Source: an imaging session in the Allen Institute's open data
# The slow handover: inhibition in the visual cortex of a mouse that stopped working

When this mouse stopped running, most of the inhibitory neurons recorded in its visual cortex quietened within a second or two. About one in ten did the opposite, and took its time. On average these cells barely changed for the first two seconds, doubled their signal by about seven, and rose further in the longest pauses. A brief halt and a real rest were therefore different states of the circuit. In the first most inhibitory cells were subdued, and in the second a different set had become active.

The handover was visible because the mouse gave up its task after twenty minutes and later took to alternating sprints with pauses, while the same pictures kept flashing. This pulled apart three things that usually go together: working, moving and seeing. The inhibitory cells cared a great deal about moving. The size of their visual responses hardly registered whether the mouse was working.

## The circuit and the experiment

Cortical inhibition comes from several families of neurons. Parvalbumin cells mainly restrain the cell bodies of excitatory neurons, and somatostatin cells their dendrites. VIP cells mainly inhibit other inhibitory cells. Lamp5 cells, which include the neurogliaform cells common in layer 1, spread a slower inhibition near the surface.

In this four-month-old female, the calcium indicator jGCaMP8s was targeted to all inhibitory families at once. Eight planes in primary visual cortex, from 42 to 294 µm deep, sampled layers 1 and 2/3 about eleven times a second. The account rests on 402 cells, leaving out those that lay at the edge of the view or appeared twice. Activity is given as ΔF/F, the percentage by which a cell's fluorescence exceeds its baseline. No molecular labels were available, so every family name attached to these cells is a guess.

The mouse watched eight natural images from its training set. One image flashed for a quarter of a second every three quarters of a second, and licking when it changed earned water. About 4% of flashes were left out. Five minutes of grey screen came before and after the hour of task, and a 30-second film, shown ten times, ended the session. The mouse reported 61 of 98 changes in the first twenty minutes and 2 of 235 afterwards. Long rests came almost only after it quit, so rest in a working mouse could not be studied.

Three descriptions recur below. Image cells (152) brightened by at least 2% on average to repeated pictures. Ramp cells (101) climbed reliably, by at least 5%, when a flash was missing. Rest cells (42) were reliably less active the faster the mouse ran. These are ends of continuous distributions: 26 cells fit two descriptions and 133 fit none.

## Rest cells take over slowly and give way quickly

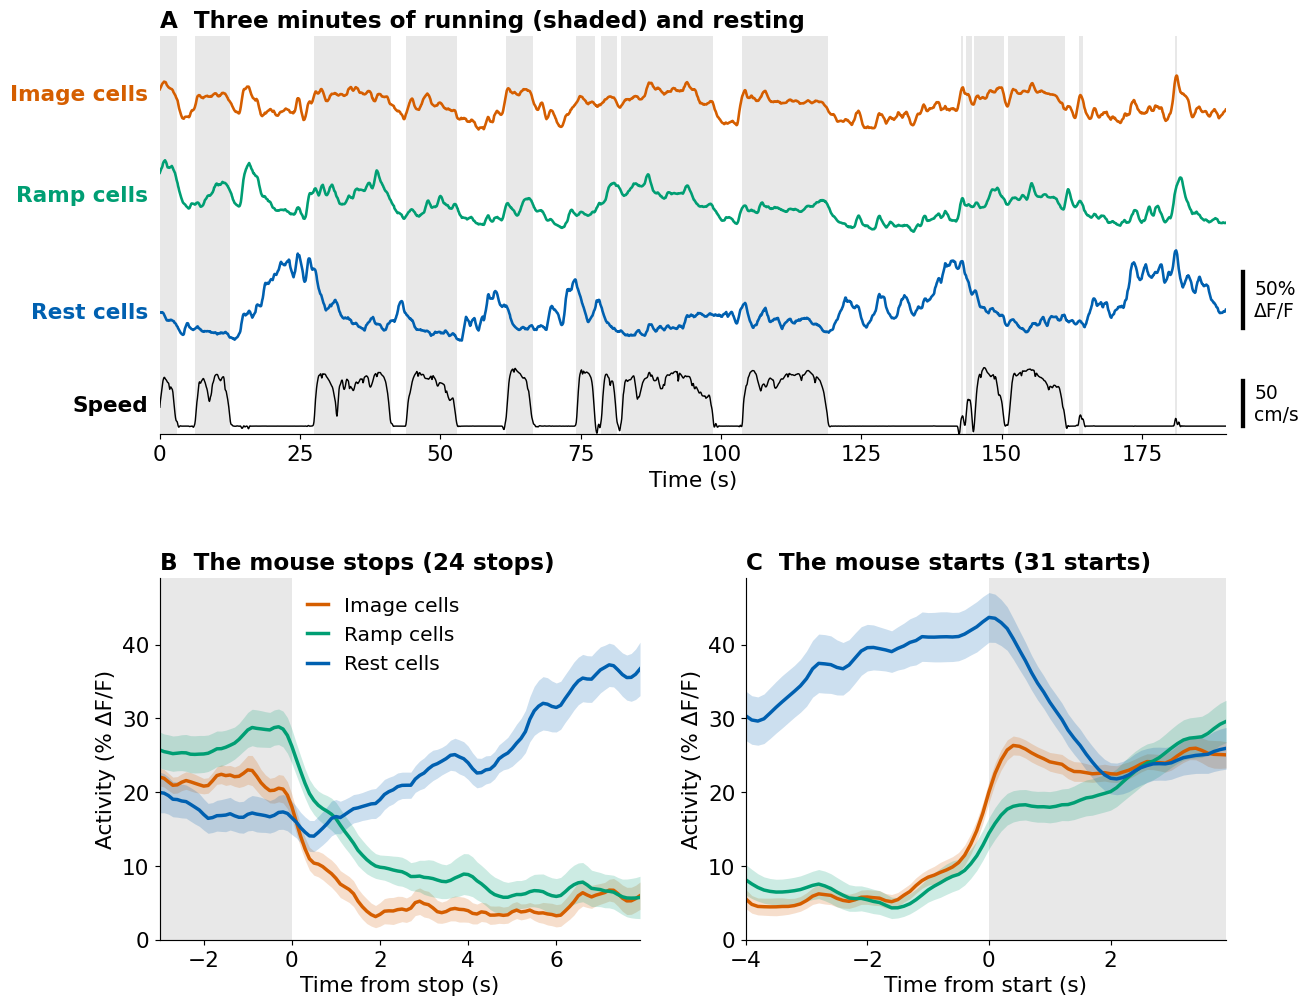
In the last 26 minutes of the task the mouse stood still about half the time. Running clearly raised the activity of 222 cells and lowered that of the 42 rest cells. With the running record shifted in time, fewer than one cell on average looked like a rest cell.

The two sides kept different clocks (panel B above; bands are standard errors). Across 24 stops lasting at least eight seconds, image cells fell from 22% to 6% and were halfway down in 0.3 s. Ramp cells were halfway down in 1.0 s. Rest cells stood at 17% before the stop, 18% one to two seconds after it, and 35% after six to eight seconds. They rose in 23 of the 24 stops and took about 5 s to get halfway to that level (plausible range 3 to 6 s). Beyond twenty seconds of stillness they averaged 58%, although the whole population, at 16%, remained below its running level of 23%. When the mouse set off again, the rest cells' signal made half its fall in 1.1 s (panel C).

Single pauses were less orderly than the average. A rise of 20 points could come anywhere from 2 to 24 s after the stop, sometimes as a jump when the picture changed.

The preference held without pictures. On the final grey screen, which played no part in choosing them, 40 of the 42 still favoured stillness, averaging 39% at rest and 13% in running. In the few stops there, their climb began sooner, after two to three seconds. The lull before it was also shallower: the population fell from 30% to 21%, against 25% to 13% in stops of at least two seconds during the task.

Rest cells were not borrowing light from the surrounding mesh of axons and dendrites, the neuropil, which brightened with running. About nine in ten were brighter at rest even before that light was subtracted. A shift of the brain under the microscope would also be expected to follow the wheel more promptly.

One possible cause is a neuromodulator that outlasts movement. Other work shows that cholinergic axons in cortex stay active throughout walking and quieten slowly afterwards (Reimer and colleagues, 2016). Inhibitory types that prefer rest tend to express more inhibitory acetylcholine receptors. They include parvalbumin basket cells, one neurogliaform subtype and a layer 1 VIP type (Bugeon and colleagues, 2022). My guess is that rest cells are released as acetylcholine falls. Neither acetylcholine nor pupil size was available to test this.

## Repeated pictures mainly drive the deeper cells

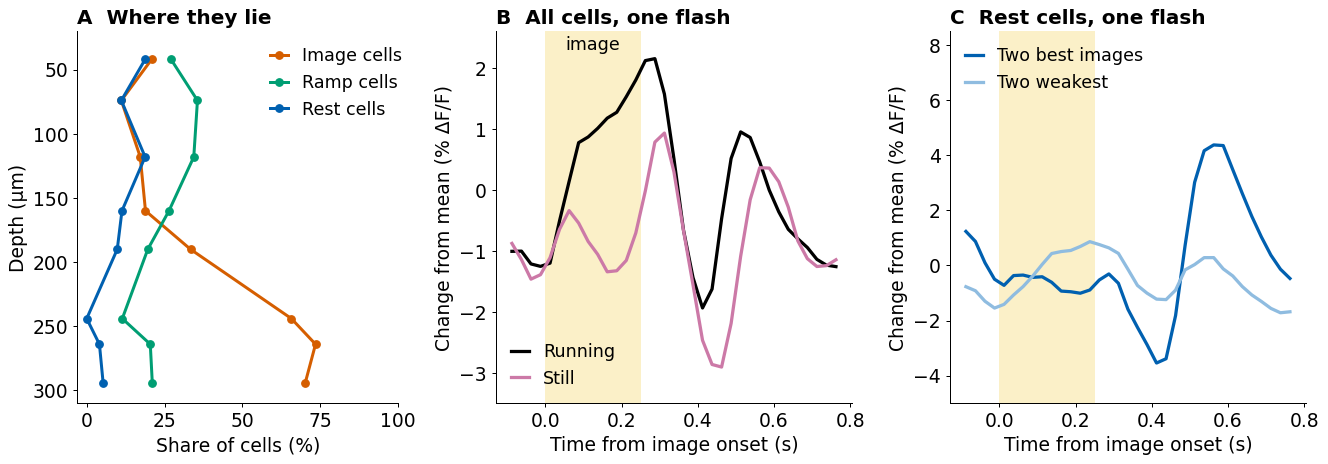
Image cells made up 17% of the cells in the three planes down to 118 µm, and 70% in the three from 244 µm down (panel A). Most of the transition lay between 160 and 244 µm. Cells whose signal dropped during the picture showed the reverse gradient, from 16% of shallow cells to 3% of deep ones. Ramp cells thinned from 32% to 18%. The image gradient is firmer than the exact shares, which were 41% and 98% with no correction for neuropil light, and 7% and 41% with an exaggerated one.

Rest cells also leaned towards the surface, with 37 of the 42 lying at 190 µm or above. That bias is less secure. Cells that preferred rest on the grey screen were spread about evenly through the depths, so the depth at which resting inhibition appears may depend on what the eyes are seeing.

The image gradient may reflect a changing cast. Parvalbumin and somatostatin cells, which pool excitation from local visually driven neurons, are known to be scarce in layer 1 and common below it. The shallowest cells lie among feedback and neuromodulatory axons. The transition came well below layer 1, however, so that border alone cannot explain it. A familiar picture seems to recruit inhibitory cells chiefly in the lower part of layer 2/3.

## A dip and a rebound follow each picture

The circuit did not simply relax when a picture vanished (panel B above). In the late part of the task, average activity peaked near the end of the flash, plunged to a trough, then rose to a second peak while the screen was blank. The trough came 0.42 s after image onset in the running mouse and 0.45 s in the still mouse. The second peak moved from 0.51 to 0.58 s. The trough was later during stillness in all eight planes. The peak was a less steady marker, since it came at 0.54 s during running earlier in the session.

The rebound was widespread. Thirty of the 42 rest cells showed it, as did about half of the other cells. The rest cells' average rise of 2.5% was about twice that of the others. It depended sharply on the picture that had just gone: 5.4% after the two best images and 0.5% after the two weakest (panel C). The same two images won in separate halves of the trials, and among the other cells too. After an omitted flash the rest cells had no rebound, so it was an after-effect of seeing and did not come from an internal metronome.

The neuropil showed the same dip and recovery, with the same favourite images, which suggests an event in the whole local network. Familiar stimuli are known to evoke lingering 4–8 Hz oscillations in mouse visual cortex (Tang and colleagues, 2023). The two peaks here, roughly a quarter of a second apart, could be one cycle of such ringing, slowed by low arousal. A delayed response to the picture's disappearance would look much the same. Either way, the rest cells' main response to a repeated picture arrived in the gap after it.

## Most omission ramps look like a return to the grey-screen state

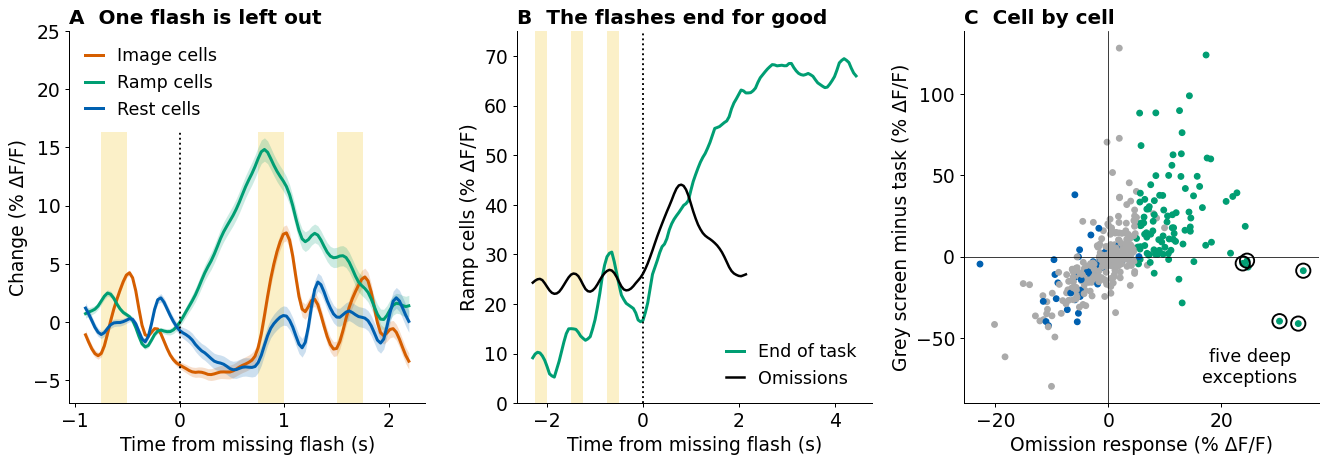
When a flash was left out, ramp cells climbed by 12% on average until the next picture cut them off (panel A; yellow bars are flashes). A quarter of all cells qualified, whereas randomly chosen moments produced at most one. Running speed did not change during the gap. Such ramps are a known trait of VIP cells in mice viewing familiar images (Garrett and colleagues, 2020), which makes VIP the best guess for many of these cells.

Not one rest cell was a ramp cell, although chance would have given about ten. In fact 38 of the 42 declined during an omission. The blank screen therefore hosted two separate kinds of inhibition, a brief rebound from the last picture and a slow climb in the absence of the next.

A ramp looks like expectation, but three observations favour something simpler. First, it did not need a working mouse. During running it measured 17% in the first twenty minutes and 16% long after the mouse had quit, though it tended to be smaller in stillness (10%). Second, when the flashes ended for good, the ramp carried on, from 17% to a plateau near 68% in under three seconds (panel B). That was a single event, and the mouse had just set off and was speeding up. Third, and more firmly, ramp cells stayed high through minutes of grey screen. Comparing running with running, 87 of the 101 were more active there than late in the task, by 23 points on average.

Across all cells, the omission response predicted this preference for grey, with a rank correlation of 0.71 (panel C). It did so even for the grey screen before the first flash of the day (0.61). Among ramp cells alone, however, a bigger ramp did not mean a stronger preference. The flashes probably hold these cells down, perhaps through somatostatin cells, and an omission reveals the first moments of their escape.

Five unusual cells resist this account. They lay at 264 to 294 µm and had five of the seven largest omission responses, 24 to 35%. Yet none was more active on prolonged grey than in the task, and two were about 40 points less active. They were also very active during the film, averaging 103% over its later showings against their own 55% in the task. They were singled out after the fact, but they are the best candidates here for cells that signal an interruption itself. More broadly, a preference for grey held for 49 of 51 shallow ramp cells and only 18 of 26 deep ones.

## The change signal outlasts the will to work

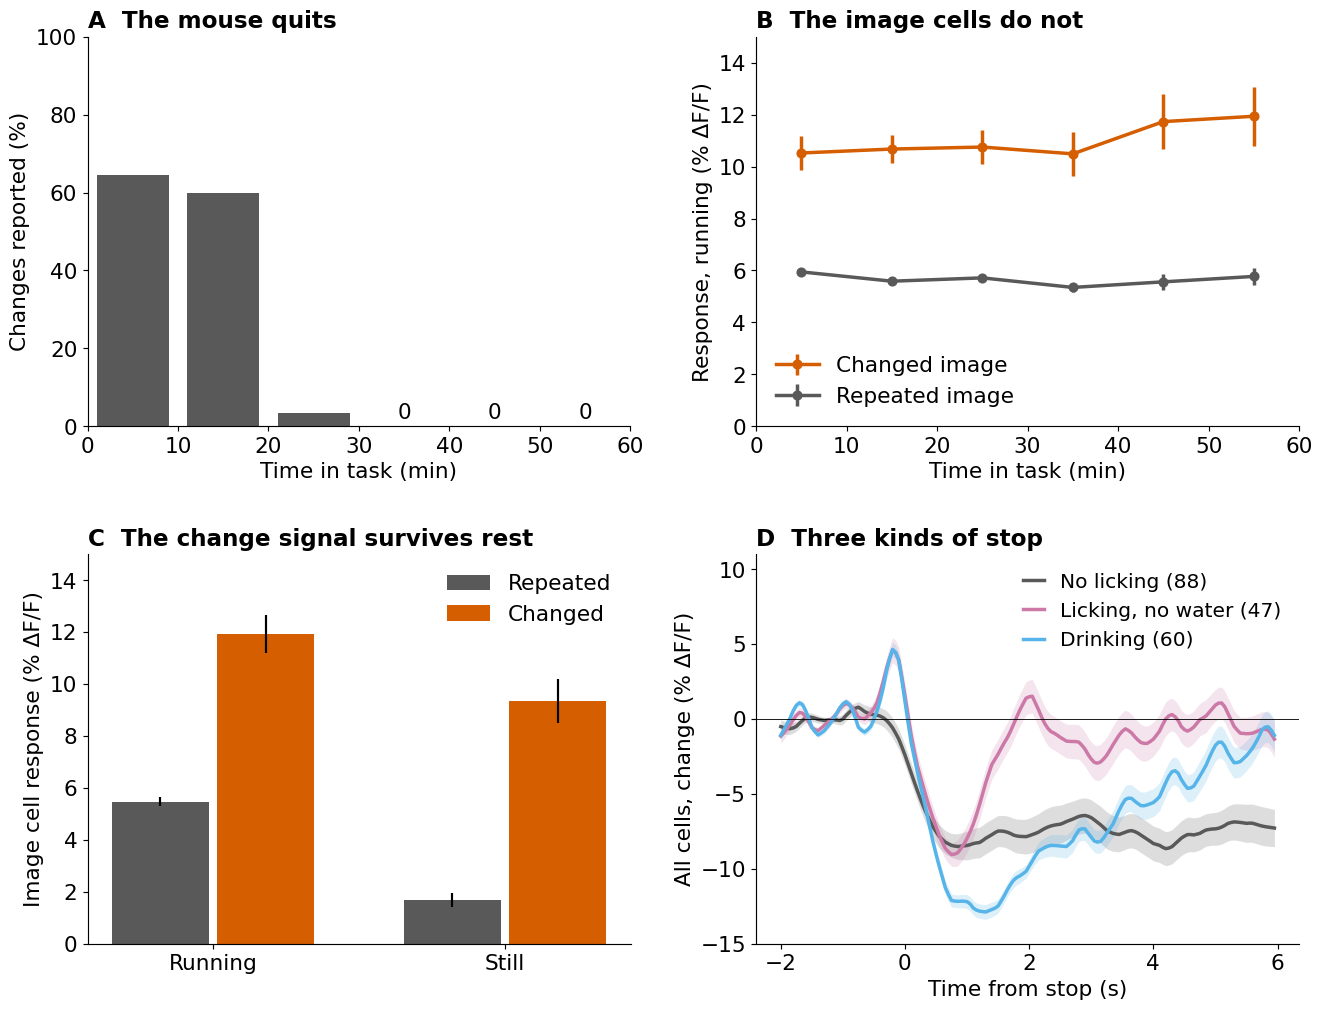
A changed picture drove 250 of the 402 cells reliably more than the repeat before it (about a third of cells under heavier neuropil correction), and none reliably less. Quitting left this signal intact (panels A and B). During running, image cells gave 10.6% to changes and 5.7% to repeats while the mouse worked, then 11.0% and 5.6% afterwards. Even in the working period, the whole population responded alike to reported and missed changes (5.4% and 5.6%).

The link to action faded while the cortical response did not. At first the mouse braked by 27 cm/s after a change. In the ten minutes after quitting it still slowed by 11 cm/s, and in the last quarter of an hour it slowed no more than for a repeat. Whatever gave way probably lay beyond these cells, in circuits for motivation or decision.

Adaptation was fast and did not accumulate over the hour. Most of the extra response was gone by the second flash of a new picture, and one omitted flash restored much of it. That fits a short-lived depression of the synapses carrying each picture, with no need for a dedicated change detector.

Stillness mattered much more than quitting (panel C). Late in the task it cut the image cells' response to repeats from 5.5% to 1.7%, but their response to changes only from 11.9% to 9.3%. A change was worth about twice a repeat in the running mouse and about five times a repeat in the still one. Rest acted more like a subtraction than a turning down of gain, as if weak, adapted input no longer reached threshold.

## Drinking opens a gap in inhibition

After a rewarded change, 335 cells fell reliably below their previous level and 14 rose. The population mean dropped from 15% to 2% within a second and a half. The mouse was running again by three seconds after the change, but the cells needed six or seven to recover. Ramp cells fell by 18 points. Rest cells, which need a longer pause than a drink provides, changed by only two and did not fill the gap.

Much of this was simply stopping. The cells that gained most from running lost most during drinking, and a stop with no licking lowered the population by 8 points (panel D), though nearly all such stops came after the mouse had quit. A stop with unrewarded licks lowered it by 7. Drinking lowered it by 12, and the excess remained after allowing for speed, starting level and time in the session. Rewarded stops involved longer slowing and several times as many licks as unrewarded licking stops, so water cannot be separated from the act of drinking. The fall appeared in every plane, and 271 cells still showed it under heavier neuropil correction.

This runs against a simple expectation. In mice learning an auditory task, reward activates most VIP cells across the cortex (Szadai and colleagues, 2022). Here the most VIP-like cells were suppressed. A well-predicted reward may carry little of that signal, leaving the loss of movement-related drive to dominate. Excitatory cells were not imaged, so the gap could mean either disinhibition or a quieting of the whole cortex.

## The same partnerships persist without pictures

Pairs of cells that fluctuated together on the grey screen also did so in the task. With the effects of running and picture identity removed, the two patterns of pairwise coupling correlated at 0.59, against at most 0.12 when cells were shuffled within planes. Pairs more than 100 µm apart gave nearly the same figure. Sharing a favourite picture predicted spontaneous coupling only weakly (0.17). These partnerships probably reflect shared state-related input more than shared visual features. Rest cells were the tightest of the three groups, with an average correlation of 0.30 against 0.14 for all pairs.

There was no sign of a direct seesaw between the groups. Rest cells and ramp cells were opposed on the final grey screen (−0.13), but the opposition vanished once running was accounted for, leaving a correlation between zero and about 0.1, below that of an average pair. They seem to respond in opposite ways to a common signal, although shared arousal could be hiding some mutual inhibition.

## A film recruits nearly everyone, once

The most active ten seconds of the session came when the film began. Over its first showing the population averaged 48%, against 26% over the other nine, and 382 of the 402 cells were more active the first time. By the second showing the mean was already down to 27%. Ramp cells rose from 48% on the preceding grey screen to 71%, so a visual scene does not always suppress them, but they settled at 40% over the later showings. VIP cells are known to switch from suppression to excitation when images are novel (Garrett and colleagues, 2020).

The mouse also ran haltingly during that first showing, and it may have seen the film on earlier days. The surge may therefore reflect a jolt of arousal at the change of scene more than visual novelty. It does show that the groups that take turns through running and resting can be recruited together. Whether the slow handover itself is typical of visual cortex is something one session in one mouse cannot settle.

